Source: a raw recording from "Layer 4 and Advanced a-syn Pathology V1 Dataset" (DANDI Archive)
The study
Alpha-synuclein preformed fibrils, which seed Lewy-like aggregates, were injected into mouse primary visual cortex (V1). Neuronal calcium was imaged in vivo to follow layer 4 activity at 3-6 months and, in another mouse line, activity at a later stage of pathology.

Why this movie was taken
It is one of many runs collected across mice and ages. Live Scnn1a-Cre:GCaMP8s mouse 1965, 3 months after injection; the file does not say whether it received fibrils or was a control. GCaMP8s, mainly in layer 4 excitatory neurons, brightens when they fire; it does not label aggregates. Two-photon imaging of one plane at 10 Hz. "DG" is read as drifting gratings; stimulus times are not stored. Left: fluorescence, fixed contrast. Right: same field, dF/F above each pixel's 30th percentile, black 0% to white +75%; fine speckle is noise, embossed edges are tissue motion. Four raw frames are averaged per frame (0.4 s), so brief events are blurred. The clip, 0-59.6 s, is raw frames 749-1348 of 1500, rigidly aligned and smoothed; bleaching is uncorrected. Scale not recorded; orientation may be rotated or mirrored.

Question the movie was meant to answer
Which cells, if any, change in fluorescence during the visual stimulation run, when, and are any changes shared across the field?

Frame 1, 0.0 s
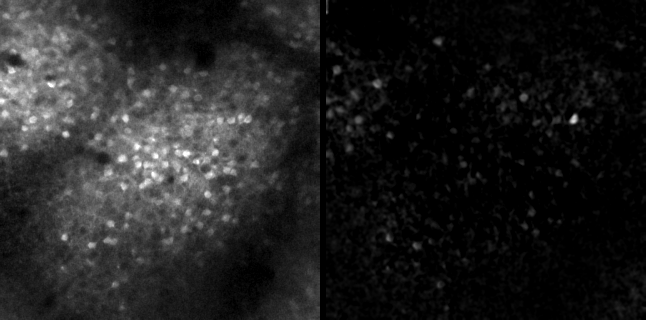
These are mainly layer 4 excitatory neurons in mouse primary visual cortex, the main recipients of visual input from the thalamus, and they pass that signal to other layers through local circuits. When a neuron fires, calcium enters through voltage-gated channels and GCaMP8s brightens, then fades as calcium is cleared, so the reporter follows spiking indirectly. In mouse V1 generally, drifting gratings drive cells according to orientation and direction, so each stimulus should recruit only a subset. The study asks whether seeded alpha-synuclein pathology alters such activity, but this mouse's treatment is unknown and aggregates are not labelled.

Labelled somata and diffuse neuropil form two dense territories separated by dim bands, probably shadows of surface vessels or uneven expression; the small dark holes are probably vessels crossing the plane.

The population is now in a sparse, low-activity state. One soma in a short row at the flank of the larger territory stands well above its own baseline, while a handful in the smaller territory and scattered others are modestly raised. Most of the brightest cells in the central cluster show little dF/F, so their brightness probably reflects indicator level or resting calcium rather than current firing. The clip begins mid-run, so the raised cells may be responding to a grating or firing spontaneously.

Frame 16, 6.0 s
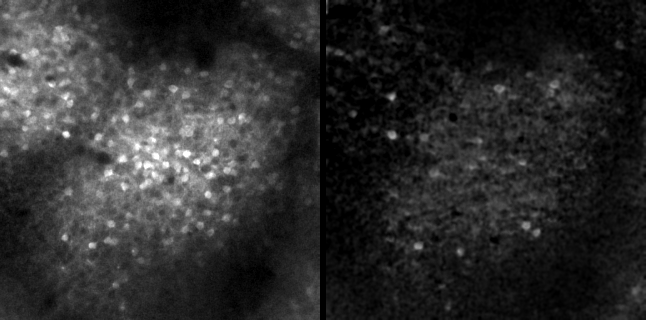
A small, changing set of neurons fires over the first 3 s, then the whole field dims and rebounds. The flank soma that led at 0 s fades within about 1 s. A soma at the lower margin of the larger territory peaks by 1.2 s and stays high to 2.8 s. By 1.6 s another marginal soma, with thin processes that are probably dendrites, and two in the smaller territory have joined it; by 2.4 s so have more cells along the margin and one on the far upper flank. The first marginal soma then fades to a trace by 4.8 s, probably as its burst ends and calcium is pumped out. A neighbouring pair farther along that margin is brightest at 2.8 s and still weakly raised at 6 s. This turnover fits either differently tuned cells taking turns or spontaneous firing.

Raw fluorescence is lowest at 5.2-5.6 s and rebounds at 6 s, by about 30% in the larger territory's neuropil, 18% in the smaller one's and over 20% in the dim surroundings. Quiet bright somata rise less (about 24%) than the neuropil around them, and the cells do not shift or lose sharpness. A shared neuropil signal, from visual input or arousal, is therefore likelier than movement, although a change in light is not excluded.

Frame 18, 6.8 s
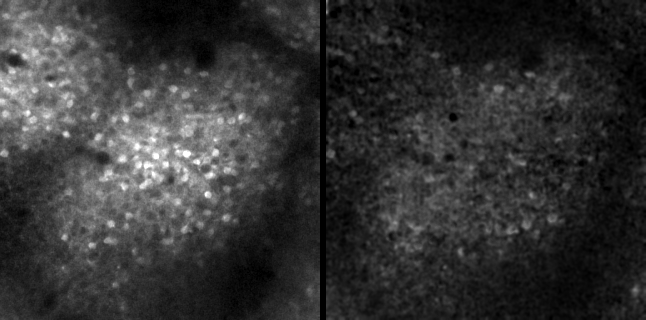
The shared rise now becomes more diffuse and reaches more of the field, while the discrete active cells fade into it. At 6 s several somata stood out at the edge of the smaller territory and along the lower margin of the larger one. Most have dimmed by 6.4 s, and by 6.8 s a weak dF/F haze covers the larger territory, strongest toward its lower flank, with a fainter lift in the smaller one.

Because the haze fills the space between somata, much of it probably comes from neuropil, where dendrites and axons of many cells sum small calcium signals. In layer 2/3 of mouse V1, such neuropil fluctuations are highly coherent across the cortical surface (PMC5519560). A common visual drive or a rise in arousal could produce this.

Movement is not a good explanation, because the cells keep the same positions and sharpness as before the rise. A few somata look dark only because they lie below their own baseline while their surroundings have risen. The faded somata have therefore probably stopped firing, or simply lost contrast against brighter neuropil. A change in illumination or detection could still add to the haze.

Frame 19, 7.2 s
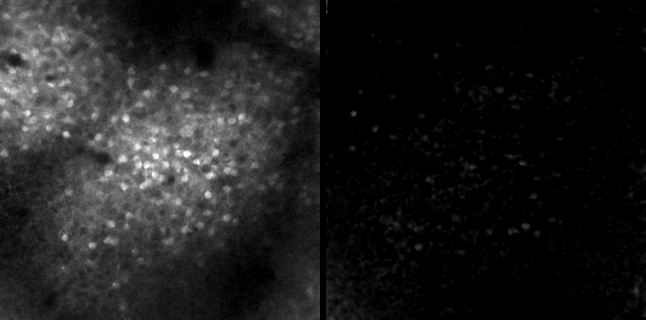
The shared rise ends abruptly. Within 0.4 s, raw fluorescence falls by about 15% in the neuropil of both territories, and by a similar amount in the vessel shadows and dim surroundings, leaving only scattered, weakly raised cells.

GCaMP8s is fast enough for much of this to be calcium clearing after a brief common input, and quiet bright somata fall slightly less (about 13%) than the neuropil. The cells stay sharp and in the same places, so tissue settling back into the imaged plane is unlikely. The equal fall in places with few labelled cells could be stray light from neuropil above and below, or a change in illumination or detection.

Two neighbouring somata on the lower margin keep a modest signal, as do another cell farther along it and one in the smaller territory. These are better candidates for real, cell-specific activity, while another marginal soma raised at 6.8 s is gone. Values below baseline are clipped, so other cells cannot be judged silent.

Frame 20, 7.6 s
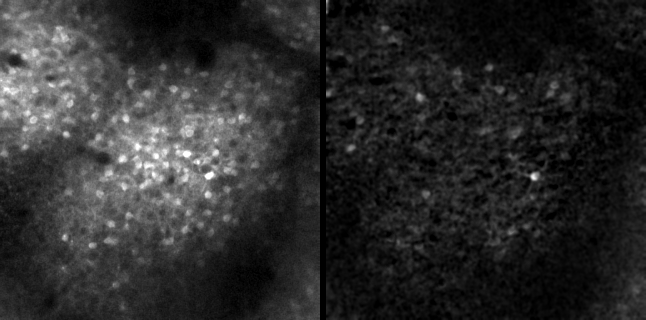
One layer 4 neuron at the flank of the central cluster now fires strongly. Within 0.4 s its soma goes from inconspicuous to the strongest dF/F in the field, and its raw fluorescence rises by about 30%, twice as much as its surroundings. Thin processes radiating from it rise too, probably dendrites in which back-propagating spikes open voltage-gated calcium channels. Movement would not easily brighten one cell and its processes so much while its neighbours only follow the general rise, so this is the most convincing single-cell event so far. It may be a preferred-grating response or a spontaneous burst.

Several other somata rise more modestly, including one between the territories, a pair on the far upper flank and one at the edge of the smaller territory. The lower-margin pair from 7.2 s has largely faded.

A weak haze also returns across both territories and the dim surroundings, again with the cells in the same places and as sharp as before. This on-off-on pattern favours a fluctuating neuropil signal shared by many cells, or a changing light level, over a shifting plane.

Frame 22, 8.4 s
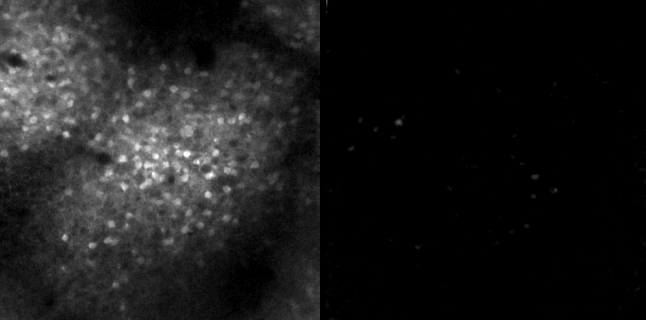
The neuron that fired at the flank of the central cluster is now recovering. Its soma falls stepwise from the strongest dF/F in the field to a faint remainder over 0.8 s, and its processes are already hard to see by 8.0 s. This fits a brief burst followed by calcium clearance, but the field dims at the same time, so the true decay is probably slower than it looks.

A soma at the lower edge of the smaller territory does the opposite: it appears by 8.0 s and stays raised at 8.4 s while almost everything around it sinks below baseline. That makes it a good candidate for cell-specific firing, either grating-driven or spontaneous.

The haze leaves unevenly, first from the flank of the larger territory facing away from the smaller one, then everywhere, including vessel shadows and sparsely labelled tissue. The cells stay sharp and aligned throughout, so tilt or a shift in depth is not supported. A shared neuropil signal clearing at slightly different times could do this, as could a change in illumination or detection. The clipped cells cannot be called inactive.

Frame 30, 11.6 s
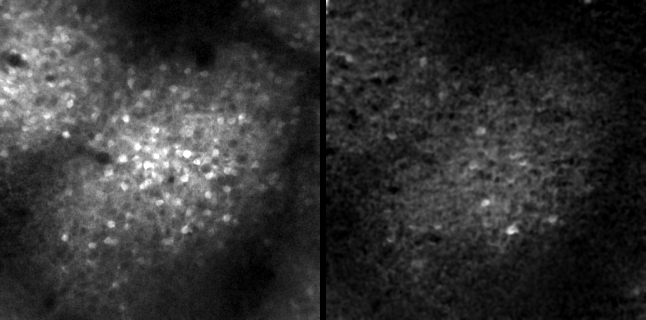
A neuron on the outer flank of the larger territory fires strongly at 8.8 s. Its soma and one attached process, probably a dendrite, rise together while its neighbours stay near baseline. The signal then fades gradually and is faint by 10.4 s, as expected for a brief burst followed by calcium clearance. A soma near the territory's upper edge peaks at 9.2 s and fades from there, still faintly visible when the field dims at 10.4 s. A lower-margin soma brightens at 9.2 s as well, by about 40% in raw fluorescence, is back down by 10.4 s and rises again at 11.6 s. It is sharp and in place before each rise, so it is probably firing in bursts. This staggered firing again fits differently tuned or spontaneously active cells.

At 11.6 s the shared rise returns within 0.4 s, by about 24% in the larger territory's neuropil and 15% in the smaller one's. The dim surroundings rise too, although the dF/F map understates dim tissue. Common visual input or arousal could contribute. The smaller territory's cells look slightly smeared and edge-shaded, so some movement now accompanies it. A soma above the marginal one, faint at 11.2 s, is also raised.

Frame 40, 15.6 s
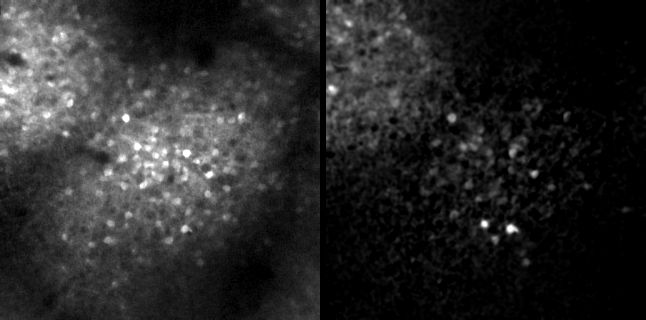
One lower-margin layer 4 neuron fires for several seconds while the imaged plane shifts, so only part of this multi-cell episode is firing. Its soma, already visible beforehand, more than doubles in raw fluorescence by 12.8 s and is still well raised at 15.6 s. GCaMP8s fades too fast for one brief burst to explain this, so it is probably firing repeatedly. The central-flank soma that fired at 7.6 s is prominent again from 12.8 to 14.4 s. A suitable grating could drive both, though the staggered onsets also fit spontaneous activity.

From 12.4 s the pattern of cells itself changes: many somata turn dark together while others appear, with little sideways shift, as expected if the tissue moved in depth. This altered pattern still holds, though less fully, at 15.6 s. The marginal soma's neighbour emerges during it, where no soma could be made out at 11.2 s, and peaks around 14.4 s. It has probably been brought into focus, although its further brightening while the pattern is steady suggests some firing too. Many weaker central rises are probably displacement. Running could cause both movement and arousal, but behaviour is not shown.

By 15.6 s the larger territory dims while the smaller one brightens diffusely, consistent with local neuropil activity or tilt.

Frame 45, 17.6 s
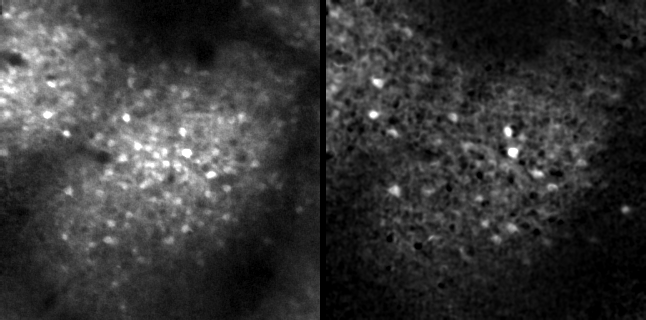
One group of layer 4 neurons is winding down as a different set lights up. Of the lower-margin pair, both stay strong to about 16.4 s and then weaken. The cell that was visible before the plane shifted declines gradually, which fits sustained firing that ends, followed by calcium clearance. Its neighbour drops first, just as the cell pattern returns toward normal at 17.2 s, so it may mainly be leaving focus. A soma on the flank facing the smaller territory and another in the central cluster persist to 17.2 s through changing haze, so they were probably active too. The first then weakens and the second is lost.

At 17.6 s two central-cluster somata and one in the smaller territory jump within 0.4 s, brightening in raw fluorescence as well, and a second smaller-territory soma, faintly raised since 16.4 s, strengthens. A new grating could recruit such a scattered set, as could arousal or spontaneous firing. However, the haze, which rose at 16.4 s and vanished from the larger territory at 17.2 s, returns in the same frame, and the plane shifts again: dark somata reappear, one directly beside a new bright cell. Some of these cells may therefore have shifted into focus; whether they stay bright as the haze clears will help decide.

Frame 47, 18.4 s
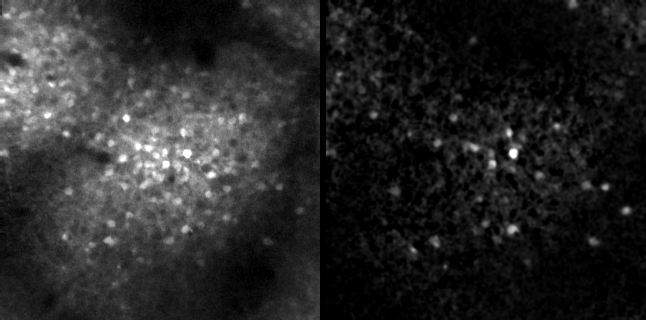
The test set at 17.6 s gives a split answer: one central-cluster neuron is very probably firing, while the smaller-territory pair is doubtful. The lower of the two central somata stays strong at 18.0 s, even as the plane moves partly back, and after the haze has gone at 18.4 s, when it is the brightest dF/F in the field, so a shift into focus alone no longer explains it. Its upper partner holds to 18.0 s and then weakens, as a shorter burst followed by calcium clearance would. One smaller-territory soma is almost lost by 18.0 s and the other is weak, fading as the haze leaves their territory first, so movement probably inflated both.

An isolated soma beyond the outer flank also stays raised throughout, a good candidate for sustained firing. A soma at the border of the field, below the smaller territory, flashes at 18.0 s, about 50% brighter in raw fluorescence, and is mostly back by 18.4 s, probably a very short burst. By 18.4 s the lower-margin soma that fired from 12 s stands out again with a few central-cluster cells against the darkened neuropil, so it has probably kept or renewed its firing. A fine process near the lower margin brightens at 18.0 s where a soma had been dark, so that is probably displacement.

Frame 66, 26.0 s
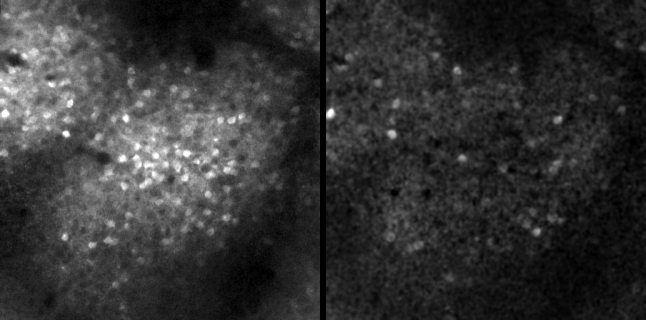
The layer 4 population has handed activity to a new set of neurons nearer the smaller territory, and one cell at that territory's edge stays active for several seconds. The central neuron from 18.4 s is weak by 19.6 s, when streaks signal movement, and no longer stands out at 20.8 s even though the haze is back, so its burst has probably ended. At 20.0-20.8 s a smaller-territory soma, two between the territories and an adjacent pair beside the central cluster are strong. Differently tuned cells answering a new grating could produce this handover, as could spontaneous activity. At 22.0-22.4 s two lower-margin somata briefly lead.

The edge neuron is prominent by 22.4 s and still raised at 26.0 s, even at 23.6 s when nearly everything else falls below baseline. This favours repeated firing over one burst. The pair diverges: one member is lost by 24.8 s, the other lasts to 26.0 s.

At 25.6 s another smaller-territory soma brightens sharply, also in raw fluorescence, and holds at 26.0 s, probably new firing. A smooth haze returns field-wide in the same step. The cells now stay sharp and in place, so shared neuropil input, or a light change, explains it better than displacement.

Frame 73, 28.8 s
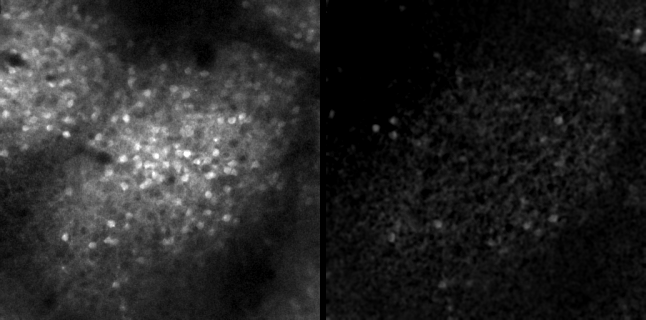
Several of the layer 4 neurons that led at 26.0 s are winding down, while neighbours at the smaller territory's edge take over. The newly bright soma there holds to 26.8 s and then fades to a trace by 28.8 s, and the long-active edge neuron weakens and is lost by 26.8 s. Just then an adjacent cell jumps and decays gradually, as a short burst followed by calcium clearance would. Another neighbour appears at 28.4 s, and the edge neuron faintly returns at 28.8 s. Nearby V1 cells can differ in tuning, so successive gratings or spontaneous firing could explain this turnover.

Lower-margin cells peak around 26.8-28.0 s, partly within a passing haze, and another soma there rises at 28.4 s, also in raw fluorescence, before dimming.

From 28.0 s the smaller territory sinks smoothly below baseline, by about 10% in raw fluorescence by 28.8 s, while the larger one stays near its usual level. The cells in the smaller territory remain sharp and in place, so tilt is not supported. A local fall in neuropil calcium or a local loss of light, for example from a widening vessel above it, is possible. The three cells still raised there probably have real, if weak, calcium signals.

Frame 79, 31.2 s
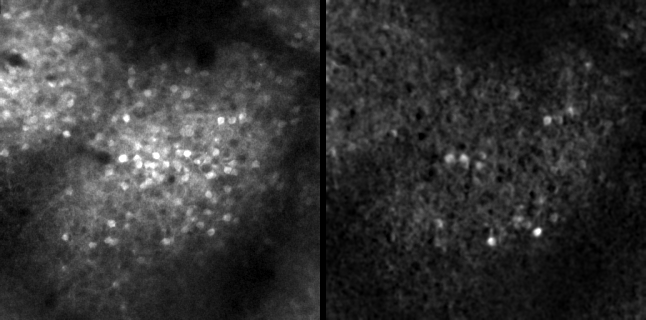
Several layer 4 neurons scattered across the larger territory now start firing almost together after about 2 s of near quiet. A soma on the flank of the central cluster leads, jumping at 30.8 s. By 31.2 s it is still raised, though weaker, and its immediate neighbour has joined it. In that same 0.4 s, two lower-margin somata become the strongest dF/F in the field and two cells in the flank row rise more modestly. The marginal pair and a flank-row cell also brighten in raw fluorescence. A grating matching their shared tuning could recruit such a scattered set, as could arousal or a spontaneous co-active event. Streaks from 30.0 s and dark somata among them mean displacement may inflate the weaker rises, but probably not the marginal pair.

The smaller territory recovered by 29.2 s, and its three raised edge cells lost their contrast in that same step. Their raw fluorescence fell by about 4-8% while the tissue around them brightened by roughly 10%. That fits weak signals ending as the neuropil returned, but they are too small to count as firm evidence of firing.

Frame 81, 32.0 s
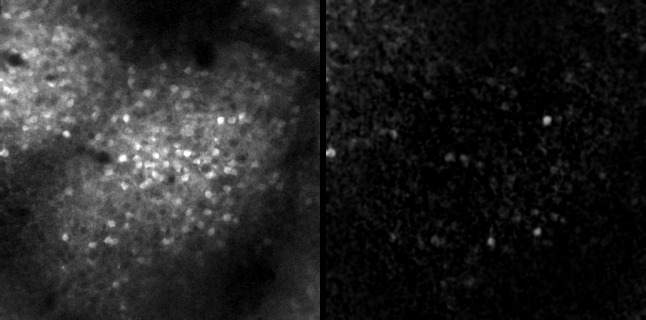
The group of layer 4 neurons that fired together at 31.2 s is now breaking up, and its members recover at different rates. One lower-margin soma drops by 31.6 s and then levels off, while its partner stays strong until then and fades by 32.0 s, with a short attached process, probably a dendrite, still faintly visible. The pair by the central cluster declines to a weak remainder. These staggered decays fit bursts of different length followed by calcium clearance, though dimming of the whole field exaggerates them.

One flank-row soma instead holds its signal and even stands out more as the larger territory sinks below baseline, so it is probably still firing. That strengthens the case for this cell, whereas its row neighbour, gone by 32.0 s, remains doubtful.

At 32.0 s a soma at the lower edge of the smaller territory brightens abruptly, in raw fluorescence too, probably new firing. It sits at the border of the imaged field, however, so displacement could contribute.

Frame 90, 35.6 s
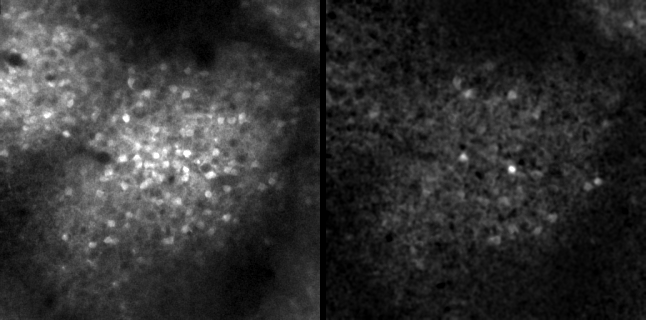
The larger territory goes through a sparse phase in which a few layer 4 neurons keep or renew their signals, then a new set brightens at 35.6 s. The soma at the lower edge of the smaller territory dips by 32.4 s, climbs again to a second peak at 34.0 s and is still raised at 34.8 s, even as nearly everything else falls below baseline from 33.6 s, so it was probably firing repeatedly; this strengthens the doubtful 32.0 s case. The flank-row soma also persists weakly to 34.4 s after a dip at 32.8 s. Both dips are present in raw fluorescence while the cells stay in place, so they probably mark pauses in firing.

A soma beside the small vessel in the smaller territory rises by 34.4 s and fades by 35.2 s, while a lower-margin soma is raised at 34.8-35.2 s and drops within 0.4 s, consistent with brief bursts.

At 35.6 s two central somata, an upper pair and an outer-flank pair stand out. A grating or spontaneous firing could recruit them, but haze returns simultaneously and dark somata lie beside both central cells as the plane begins to shift, so displacement may have brought some into focus.

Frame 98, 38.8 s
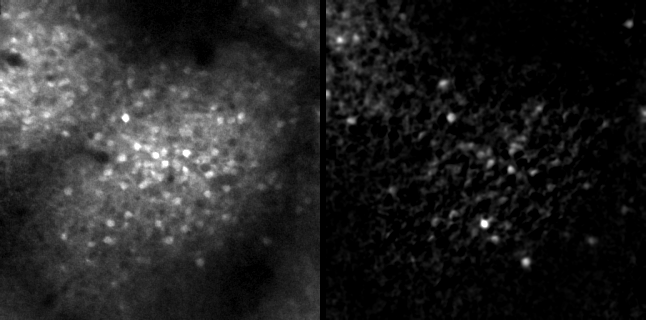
The imaged plane shifts again in depth as several layer 4 neurons brighten, so firing and refocusing have to be separated. From about 36 s the pattern of dark and bright somata closely resembles that of 12-19 s. The larger of the two central cells from 35.6 s was already at full strength when this shift was only beginning, so it was probably firing at first. It stays raised through 38.4 s, but it also looked brighter in the earlier shift, so its persistence is less certain. Its companion is lost by 36.0 s and remains doubtful.

By 36.8 s a soma in the lower part of the larger territory becomes the strongest dF/F in the field and still is at 38.8 s. It is the marginal neighbour that emerged around 13-15 s, and in between no soma could be made out there. It has probably been moved into focus again; firing may add to it. A cell on the flank facing the smaller territory is raised in both episodes too. Running or another change of state could shift the tissue and drive cells together. A soma between the territories peaks at 37.2 s and fades within about a second, like a short burst followed by calcium clearance.

An isolated cell beyond the lower margin brightens steadily to 38.8 s while the plane holds its shifted position, so it is probably firing.

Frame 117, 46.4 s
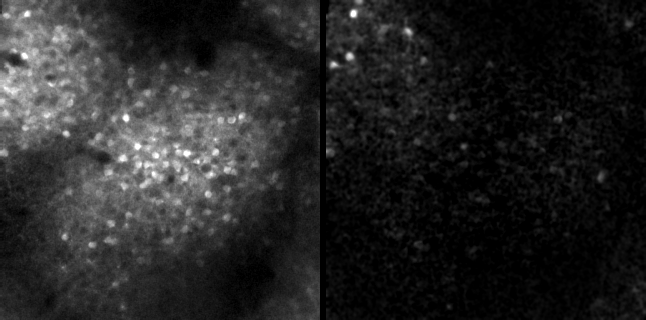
A scattered group of layer 4 neurons brightens together, then activity shifts from the larger territory to the smaller one. By 40.0 s two central-cluster somata and one on its lower flank join the flank and lower cells already raised, with several also brighter in raw fluorescence, while an isolated cell beyond the dim band becomes strong. A grating that suits them all, or arousal, could recruit so many, but the plane is still shifted. The isolated cell and one between the territories did not brighten much in the earlier shift, so they are better evidence of firing than the lower soma.

The group then breaks up unevenly. The lower soma weakens by 41.2 s, partly as the plane drifts. One central neuron stays strong to 44.0 s, through the smearing at 42.4 s and after the plane has nearly returned, so it was probably firing repeatedly. A soma in the lower part of the larger territory jumps at 42.8 s, peaks at 43.2 s and is weak by 44.0 s, like a burst followed by clearance. The flank cell vanishes at 42.4 s and returns, probably hidden by displacement. The cell beyond the lower margin persists to 44.0 s, which supports firing.

By 46.4 s the larger territory is nearly quiet, while four smaller-territory somata stand out, including one beside the small vessel. At least two brighten in raw fluorescence, probably new firing driven by another grating or arising spontaneously.

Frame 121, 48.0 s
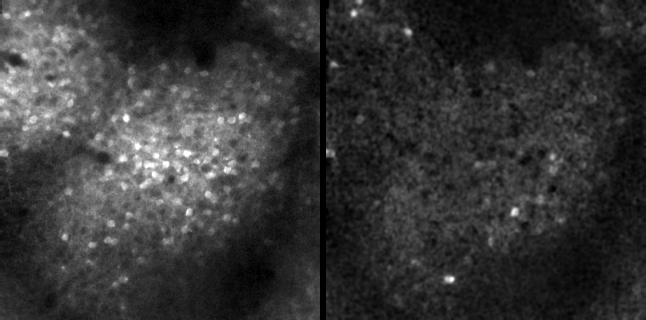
The burst of layer 4 activity in the smaller territory winds down unevenly, and new neurons then fire in the larger one. The soma beside the small vessel fades by 47.2 s, as expected when firing stops and calcium is cleared. Its neighbour and another cell near the field's edge weaken but persist to 48.0 s, while the one toward the dim band climbs to a peak at 47.2 s and is still raised at 48.0 s. These staggered courses suggest firing of different durations.

A soma on the outer flank of the central cluster rises at 46.8 s and is lost by 47.6 s, probably a short burst. At 48.0 s, a lower-margin soma and an isolated one beyond it jump within 0.4 s, also in raw fluorescence, so both are probably firing, driven by a grating or spontaneously. Haze fills the larger territory in that same step, and raw fluorescence in the dim band rises by a similar proportion, about 12%, even though it looks spared in the dF/F map. The cells stay sharp and in place, so shared neuropil input spreading as stray light, or a change in illumination, fits better than displacement.

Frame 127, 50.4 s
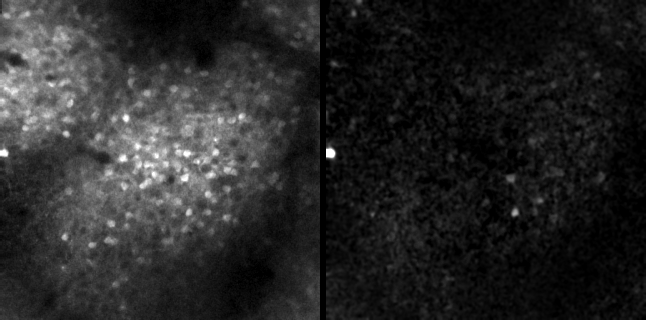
Individual layer 4 neurons fire in a staggered sequence, ending with the strongest response of this stretch, in a soma at the lower edge of the smaller territory. That cell is modest through 49.6 s, then jumps within 0.4 s, brightening in raw fluorescence along with a thin attached process, probably a dendrite. It stays intense at 50.4 s while most of the field falls back close to baseline, so it is very probably firing hard. This is the border cell from 32.0 s, and my displacement concern about it now matters less.

Before that, one smaller-territory soma jumps at 48.4 s and another at 48.8 s; both fade over about a second, like short bursts followed by calcium clearance. A soma on the near flank of the central cluster follows at 49.2 s. The isolated cell from 48.0 s is mostly gone by 48.4 s, whereas its lower-margin companion stays strong to 49.6 s and then weakens, suggesting repeated firing. Successive gratings or spontaneous activity could produce this turnover. The haze at 48.4 and 50.0 s comes and goes without any shift of the cells, which favours shared neuropil activity or a change in light over movement.

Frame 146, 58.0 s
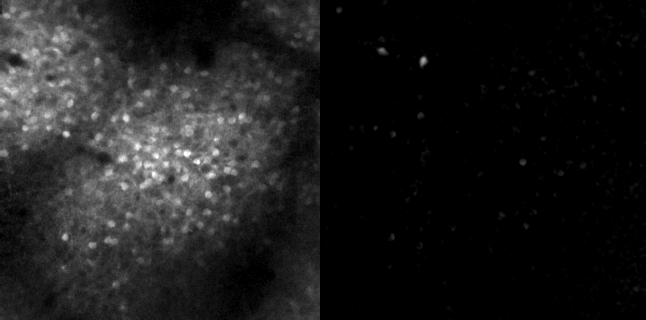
Three layer 4 neurons outlast the border cell's burst, and activity then moves through the central cluster to the smaller territory. The border cell is fading by 51.6 s and lost by 52.8 s, as expected when firing stops and calcium is cleared; it is raised again at 53.6 s and more clearly at 55.2 s, so it probably fires in repeated bursts.

At 52.8 s a soma at the smaller territory's edge and two along the lower margin are strong, the first two clearly brighter in raw fluorescence. All three leave traces at 54.4 s while the field sinks below baseline, so they were probably firing. A suitable grating could recruit such a separated trio, as could spontaneous co-activity. Another lower-margin soma leads at 56.0-56.4 s. The edge soma strengthens again at 56.8 s, suggesting renewed firing, although partial recovery of the field probably helps.

A central soma also becomes strong at 56.8 s and is weak by 58.0 s. At 57.2 s three somata along the smaller territory's flank toward the larger one jump together. The lower two fade by 58.0 s while the upper one stays prominent, so they were probably firing for different times, since the cells do not shift and field-wide dimming would hide signals rather than create them. A second smaller-territory soma appears only at 58.0 s and is less certain.

